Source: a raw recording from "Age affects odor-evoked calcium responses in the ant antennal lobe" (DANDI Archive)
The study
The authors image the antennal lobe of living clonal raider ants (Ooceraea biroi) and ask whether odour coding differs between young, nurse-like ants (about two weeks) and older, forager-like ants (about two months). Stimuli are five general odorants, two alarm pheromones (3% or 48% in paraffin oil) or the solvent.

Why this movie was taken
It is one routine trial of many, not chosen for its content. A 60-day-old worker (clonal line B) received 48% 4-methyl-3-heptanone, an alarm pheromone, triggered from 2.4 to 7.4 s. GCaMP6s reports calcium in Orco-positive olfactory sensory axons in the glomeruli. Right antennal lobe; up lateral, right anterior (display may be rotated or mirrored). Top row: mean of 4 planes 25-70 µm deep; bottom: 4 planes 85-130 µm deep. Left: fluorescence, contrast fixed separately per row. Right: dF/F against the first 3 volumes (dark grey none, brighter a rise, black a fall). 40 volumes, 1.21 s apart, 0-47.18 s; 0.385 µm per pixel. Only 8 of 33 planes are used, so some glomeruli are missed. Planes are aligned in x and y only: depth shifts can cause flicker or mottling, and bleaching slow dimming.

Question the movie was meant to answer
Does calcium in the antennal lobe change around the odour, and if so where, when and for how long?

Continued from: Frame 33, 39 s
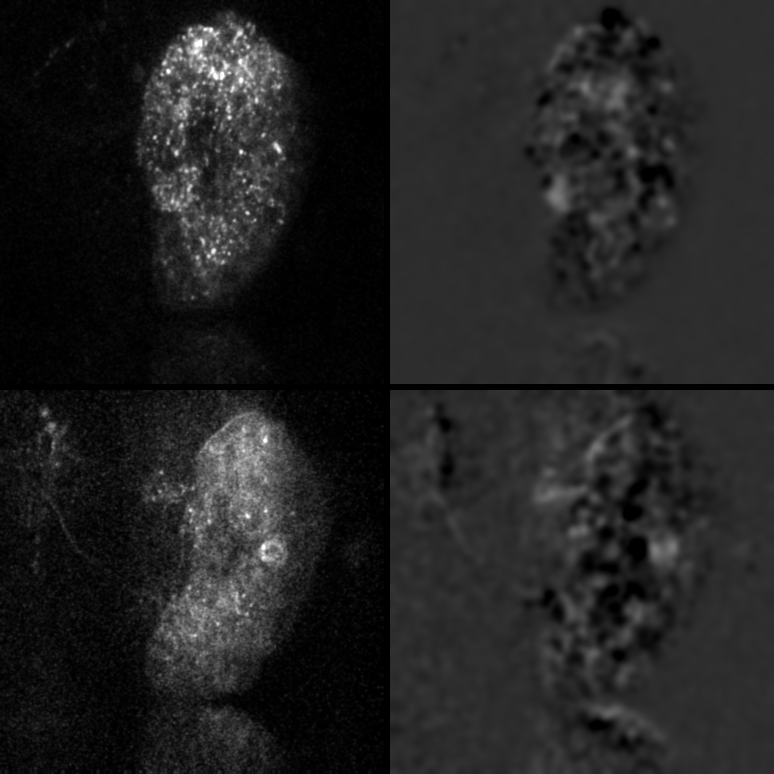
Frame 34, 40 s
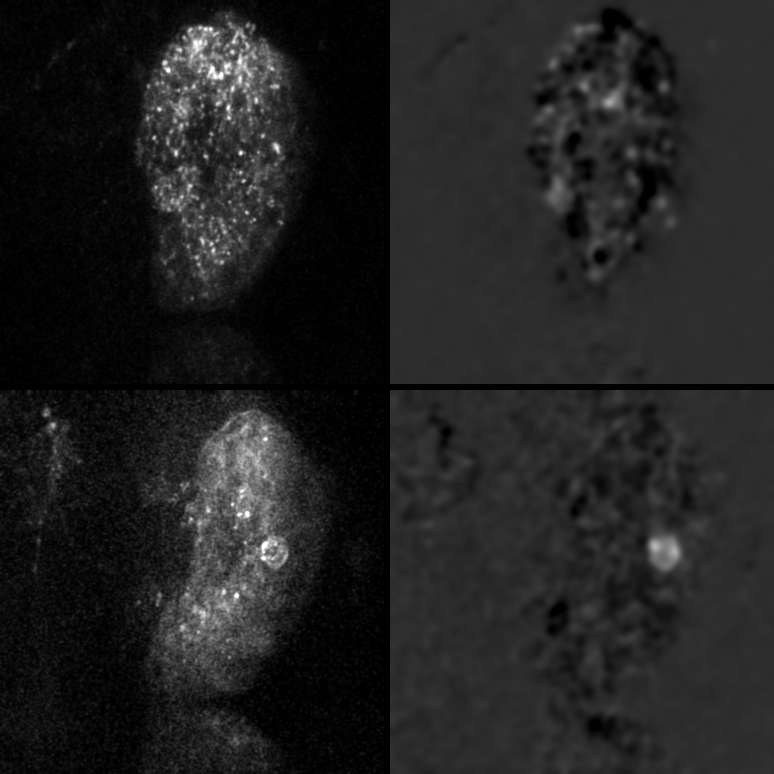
The deep glomerulus's sensory terminals still hold raised calcium about 33 s after the alarm pheromone switched off, so the dimming at 39 s was again brain movement. Within one volume its dF/F returns as a compact, sharply bounded patch, and its axons form a full ring with puncta inside. Resting puncta elsewhere in the deep lobe reappear, while the lateral rim, posterior fibres and edge of the neighbouring labelled tissue fade, as they did at 36 s. This second recovery fits recurring displacement of the brain, not two bouts of firing. The excess fluorescence is now only about 60% of its plateau, although the deep lobe is back near its original depth, so calcium has probably been falling slowly. Lingering pheromone and slow calcium clearance remain possible.

The shallow planes have not returned: their mottling stays strong, and the lateral rise narrows to a small spot without moving away. Planes in a volume are scanned at different moments, so a brief movement can displace the shallow planes and spare the deep ones. The shallow posterior glomerulus keeps only a narrower, weaker rise, so its input remains uncertain. The deep posterior dark spot is clear again at this depth, so inhibition there remains unproven.

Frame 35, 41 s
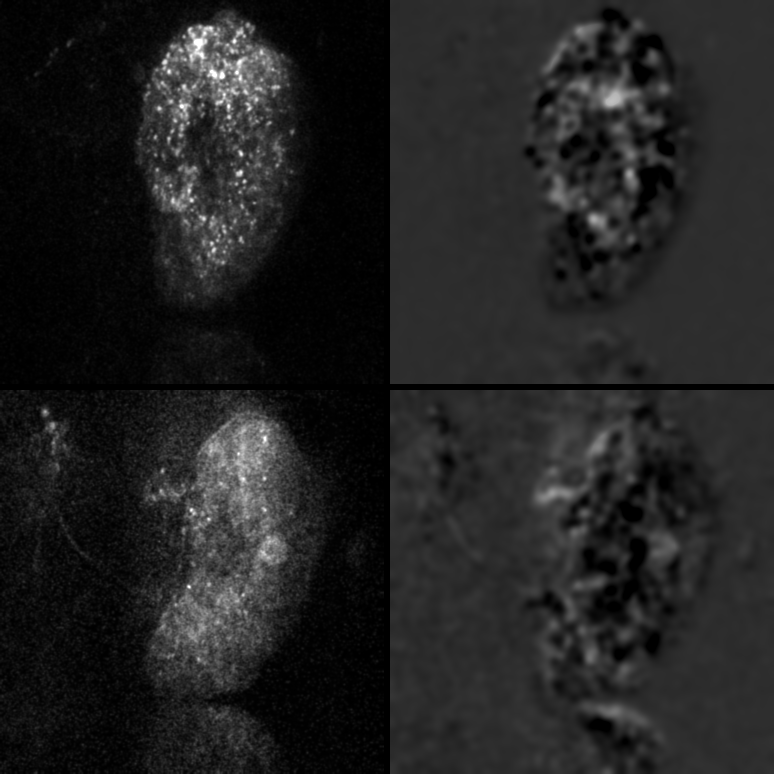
The brain has probably shifted in depth a third time, so the deep glomerulus's abrupt dimming still doesn't show that its sensory axons have stopped responding. Within one volume its compact dF/F patch becomes a faint smear and its axons a smaller, blurred ring. As at 35 and 39 s, resting puncta across the deep lobe drop out together, while fibres beside the posterior margin and the edge of the neighbouring labelled tissue brighten. A fine process farther posterior also comes into view, which calcium clearance in one glomerulus can't explain. Displacements are now closer together, perhaps because muscle or gut activity has increased, but one volume per 1.21 s can't resolve a rhythm. The slow calcium decline can't be followed in this volume.

The deep posterior dark spot loses its compact form, further favouring displaced tissue over inhibition. In the shallow lobe, central-lateral and medial rises appear among strong falls, so they are probably displaced axons, and the posterior glomerulus's weak rise is uninterpretable.

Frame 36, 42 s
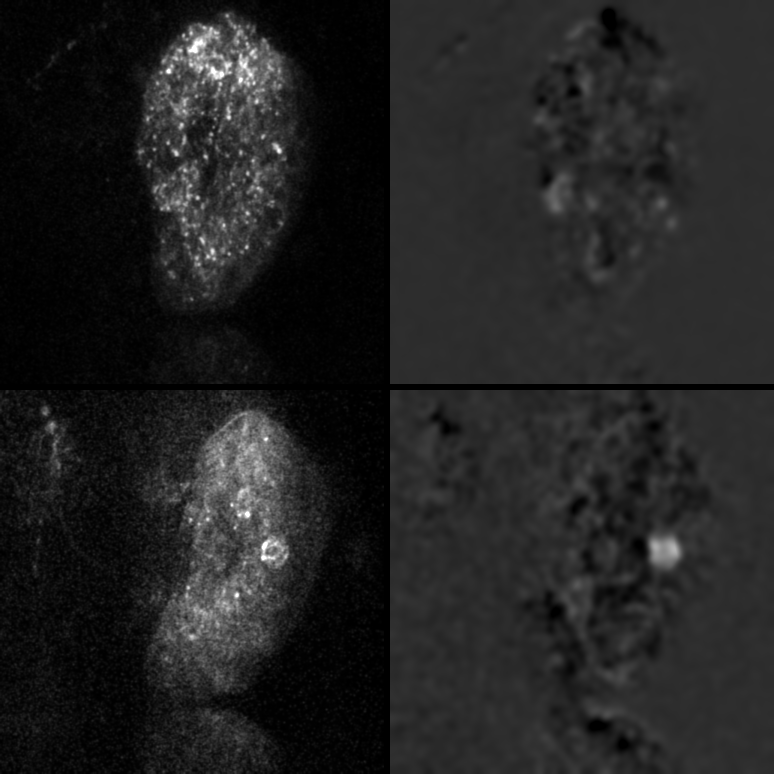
The deep glomerulus's sensory terminals still hold raised calcium about 35 s after the alarm pheromone switched off, so the dimming at 41 s was a third displacement of the brain. Within one volume its dF/F returns as a compact, filled patch, and its axons again form a crisp ring. Resting puncta elsewhere in the deep lobe reappear, while the posterior fibres fade. The patch is now fairly even, so the graded interior at 40 s was probably a difference in depth. Its overall level matches that at 40 s, little more than half the plateau excess, which fits a slow fall in calcium interrupted by movement. Lingering pheromone or slow clearance from the terminals remains the likeliest explanation.

The strong central-lateral and medial rises in the shallow lobe disappear with the return, confirming that those glomeruli were not recruited. The shallow posterior glomerulus keeps a modest rise as the surrounding mottling subsides, which makes weak, lasting input more plausible. Residual falls at the lobe margins and in the neighbouring labelled tissue suggest the brain has not returned exactly to its starting position.

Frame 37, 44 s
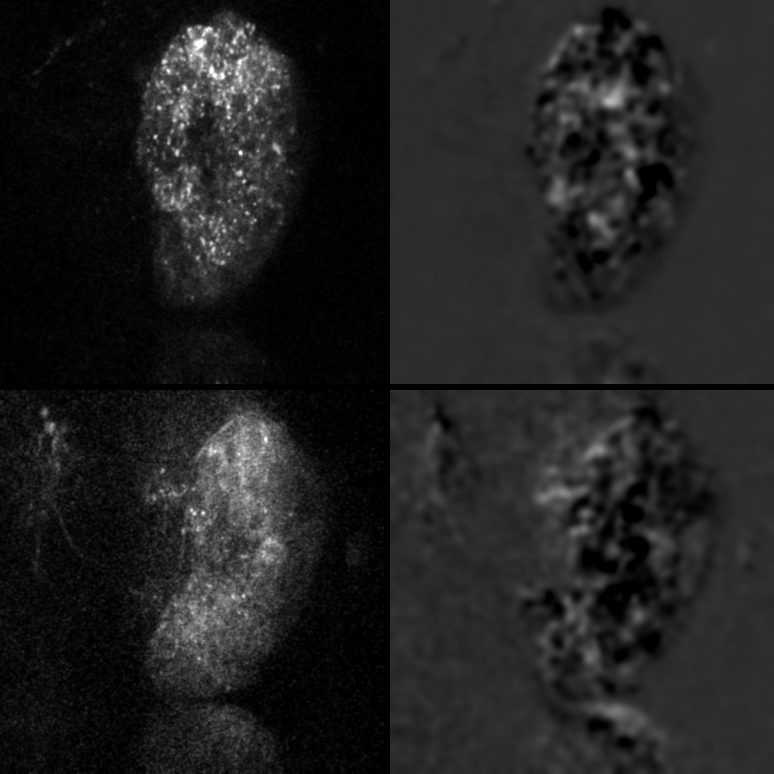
The brain has probably shifted in depth a fourth time, so the deep glomerulus's near-total loss of dF/F doesn't show that its sensory axons have fallen silent. Its terminals held raised calcium one volume earlier, about 35 s after the alarm pheromone ended. Now only a faint smear remains, and the crisp axon ring has become a blurred clump. Resting puncta and their dF/F fall across the central deep lobe together, while fibres beside the posterior margin, the posterior-lateral rim and the edge of the neighbouring labelled tissue brighten, and the fine process farther posterior returns.

The shallow central-lateral and medial rises resemble those at 41 s, so the tissue probably moves to a similar position each time rather than recruiting new glomeruli. Since 39 s, displaced and restored volumes have alternated in the deep planes, which suggests repetitive muscle or gut movement, though its true rhythm could be faster than this sampling shows. The shallow posterior glomerulus's small rise can't be interpreted here.

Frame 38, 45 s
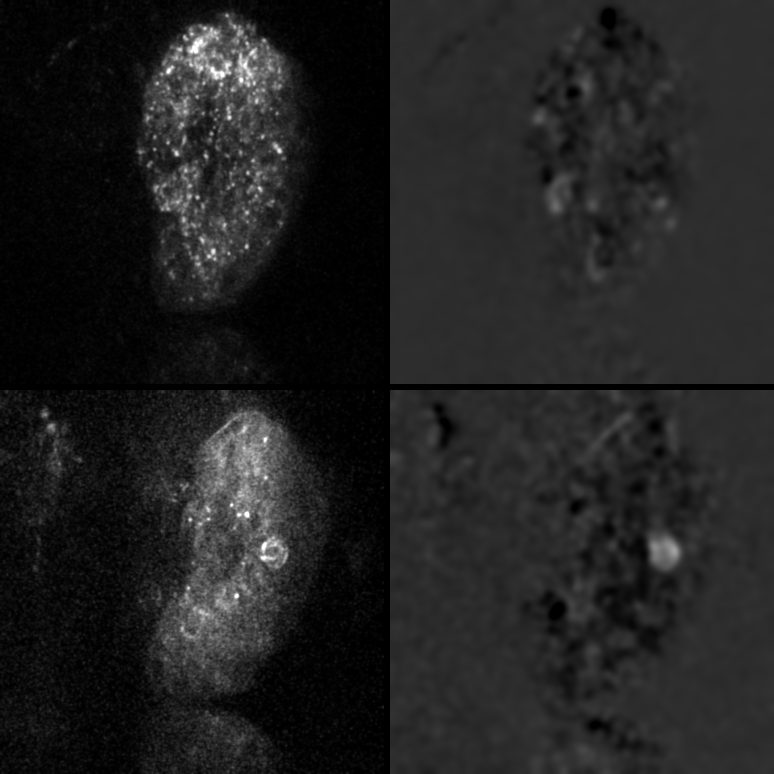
The deep glomerulus's sensory terminals still hold raised calcium about 37 s after the alarm pheromone switched off, so the near-total loss at 44 s was a fourth displacement of the brain. Within one volume its dF/F returns as a compact, sharply bounded patch and its axons as a crisp ring, while resting puncta reappear across the deep lobe and the fibres beside its posterior margin fade. So fast and complete a return of the structure fits tissue moving back into the sampled planes, not fresh firing. The patch is dimmer than at 42 s although the deep lobe is at a similar depth, so calcium is probably still falling between displacements. Lingering pheromone or slow calcium clearance could both sustain what remains.

The strong central-lateral and medial rises in the shallow lobe vanish again, so those glomeruli were not recruited. The shallow posterior glomerulus keeps a crescent-shaped rise, as at 36 s, consistent with weak, lasting input. A thin rise along the deep lateral rim and a faint medial crescent in the shallow lobe suggest residual displacement, which could also shape that crescent.

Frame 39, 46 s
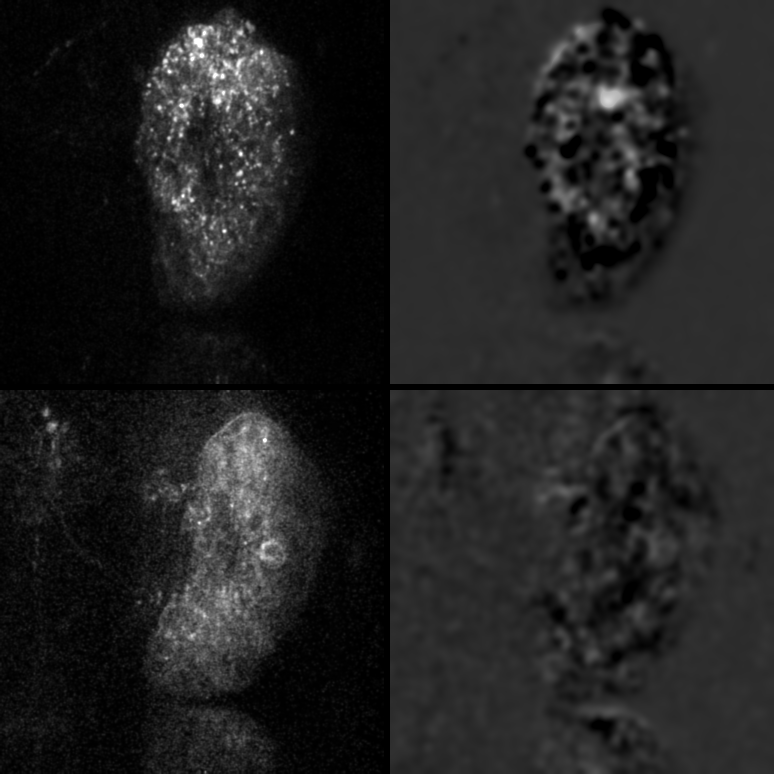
The brain has probably shifted in depth a fifth time, so the deep glomerulus's fall to near-baseline dF/F is not evidence that its sensory axons have stopped responding. Its terminals held high calcium one volume earlier, about 37 s after the alarm pheromone ended. Its axons now form a smaller, duller ring, while most resting puncta across the deep lobe drop out together and the fibres beside its posterior margin brighten. A second ring of axons appears near that margin without a matching filled dF/F patch, as expected if another glomerulus has moved into the planes rather than been recruited. The fine process farther posterior also returns.

The strong central-lateral rise in the shallow lobe recurs with a weaker medial one among widespread falls, again fitting a repeated tissue position. Displaced and restored volumes still alternate, perhaps through rhythmic muscle or gut movement. The shallow posterior glomerulus has lost its crescent in the mottling, so its weak input can't be judged here.

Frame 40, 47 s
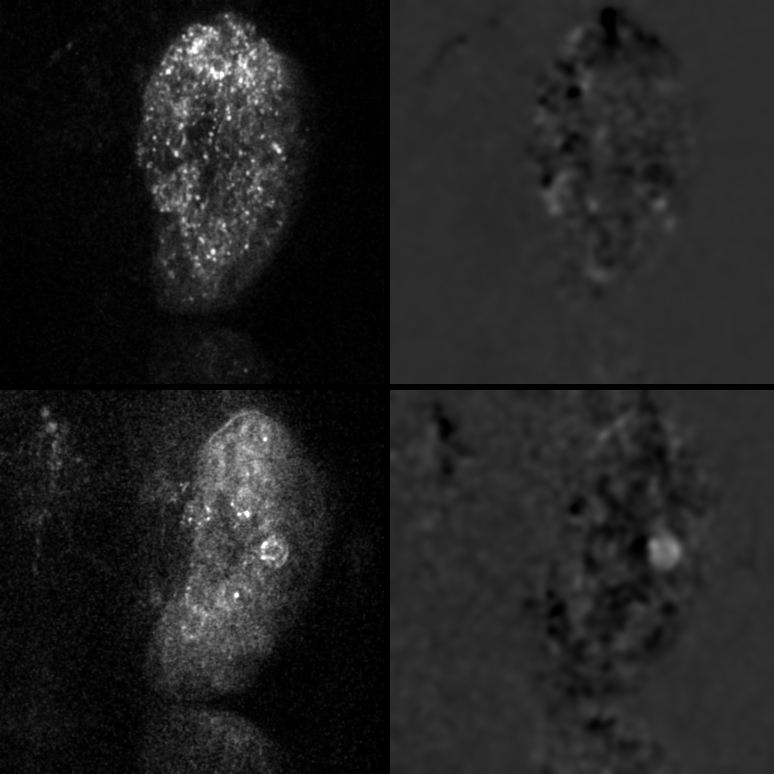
The deep glomerulus's sensory terminals still hold raised calcium almost 40 s after the alarm pheromone switched off, so the loss at 46 s was a fifth displacement of the brain. Within one volume its dF/F returns as a compact, fairly even patch over a full ring of axons, while resting puncta reappear nearby and the posterior fibres fade. The second ring near the posterior margin gives way to scattered puncta, and the strong shallow central-lateral rise vanishes, so neither was recruited.

The axons now keep only about half of the excess fluorescence they held on the plateau. Volumes at a similar depth since 36 s have fallen step by step while the rest of the deep lobe dimmed by only a few percent, so a slow decline in calcium is likely, but the recording ends before recovery. Lingering pheromone, prolonged firing and slow calcium clearance remain unseparated.

The shallow posterior glomerulus again shows a faint crescent, but similar small rises elsewhere keep its weak input uncertain. In these planes, the trial therefore shows one convincing response: focal, starting within seconds of the odour and long outlasting it.

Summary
In the ant antennal lobe, sensory axons deliver odour input to glomeruli, and GCaMP6s reports calcium in those axons before they signal to the lobe's own neurons. At rest (0-1 s) no glomerulus stood out. After 4-methyl-3-heptanone began at 2.4 s, the axons of one deep glomerulus, midway along the lobe near its anterior side, probably began responding by about 5 s and were clearly active by 7 s. Their calcium kept rising steeply to about 10 s, after the odour ended at 7.4 s, then stayed high, at nearly double resting fluorescence, until about 23 s. From 24 s it declined slowly, and about half of the plateau excess remained at 47 s. Lingering pheromone, prolonged firing or slow calcium clearance could sustain it. The response never spread to neighbours. A shallow posterior glomerulus may have received weak, fluctuating input. At 35, 39, 41, 44 and 46 s the brain probably shifted in depth, briefly hiding the deep glomerulus, which reappeared within one volume each time.

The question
Yes, calcium changed around the odour. The movie answers where and when fairly clearly, but how long only partly. One deep glomerulus responded convincingly: it looked like an unremarkable ring at 0 s, was emerging at 5 s, was clear at 7 s and was strong at 12 and 18 s. It remained active at 42 and 47 s, so the response lasted at least 40 s and its end was not recorded. The decline is probably real, because volumes at similar depths show it and the rest of the deep lobe dimmed by only a few percent. In another recording from this ant with the same odour, a matching deep glomerulus responded and was nearly back to baseline by 47 s; at 48% ethylpyrazine the matching region did not rise, so this is not a response to any odour puff. The shallow posterior patch (8, 35 and 42 s) remains uncertain: it was the strongest shallow rise from 6 s, but did not recur in that second pheromone recording. Unsampled planes could hide other responders, and without a solvent trial pheromone specificity is not proven.

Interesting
1. Calcium far outlasted the odour. In fly sensory axons most responses return to baseline within about 20 s, though some are prolonged [PMC5960692]. Pheromone lingering at this high dose could do this, as could prolonged firing or slow terminal clearance, and alarm input might benefit from persistence. I am confident of the persistence but not its cause. Measuring odour leaving the chamber, recording antennal spikes and repeating at 3% would help separate these.

2. The responding axons formed a ring with fewer puncta inside (18, 42 s). Sensory terminals may concentrate at the glomerular rim, leaving the core to other neurites. I am fairly sure of the ring here, but not of its wiring. High-resolution stacks with sensory axons, projection neurons and synapses labelled would test it.

3. The brain's displacements began late and from 39 s nearly alternated between volumes in the deep planes; at 40 s only the shallow planes were displaced, so each movement may be shorter than a volume. Muscle or gut activity is plausible. A delayed alarm-related motor response is a weaker guess, since they began almost 28 s after odour offset and no such late series occurred in this ant's second pheromone recording. Faster imaging with a body camera, compared with solvent trials, would test both.

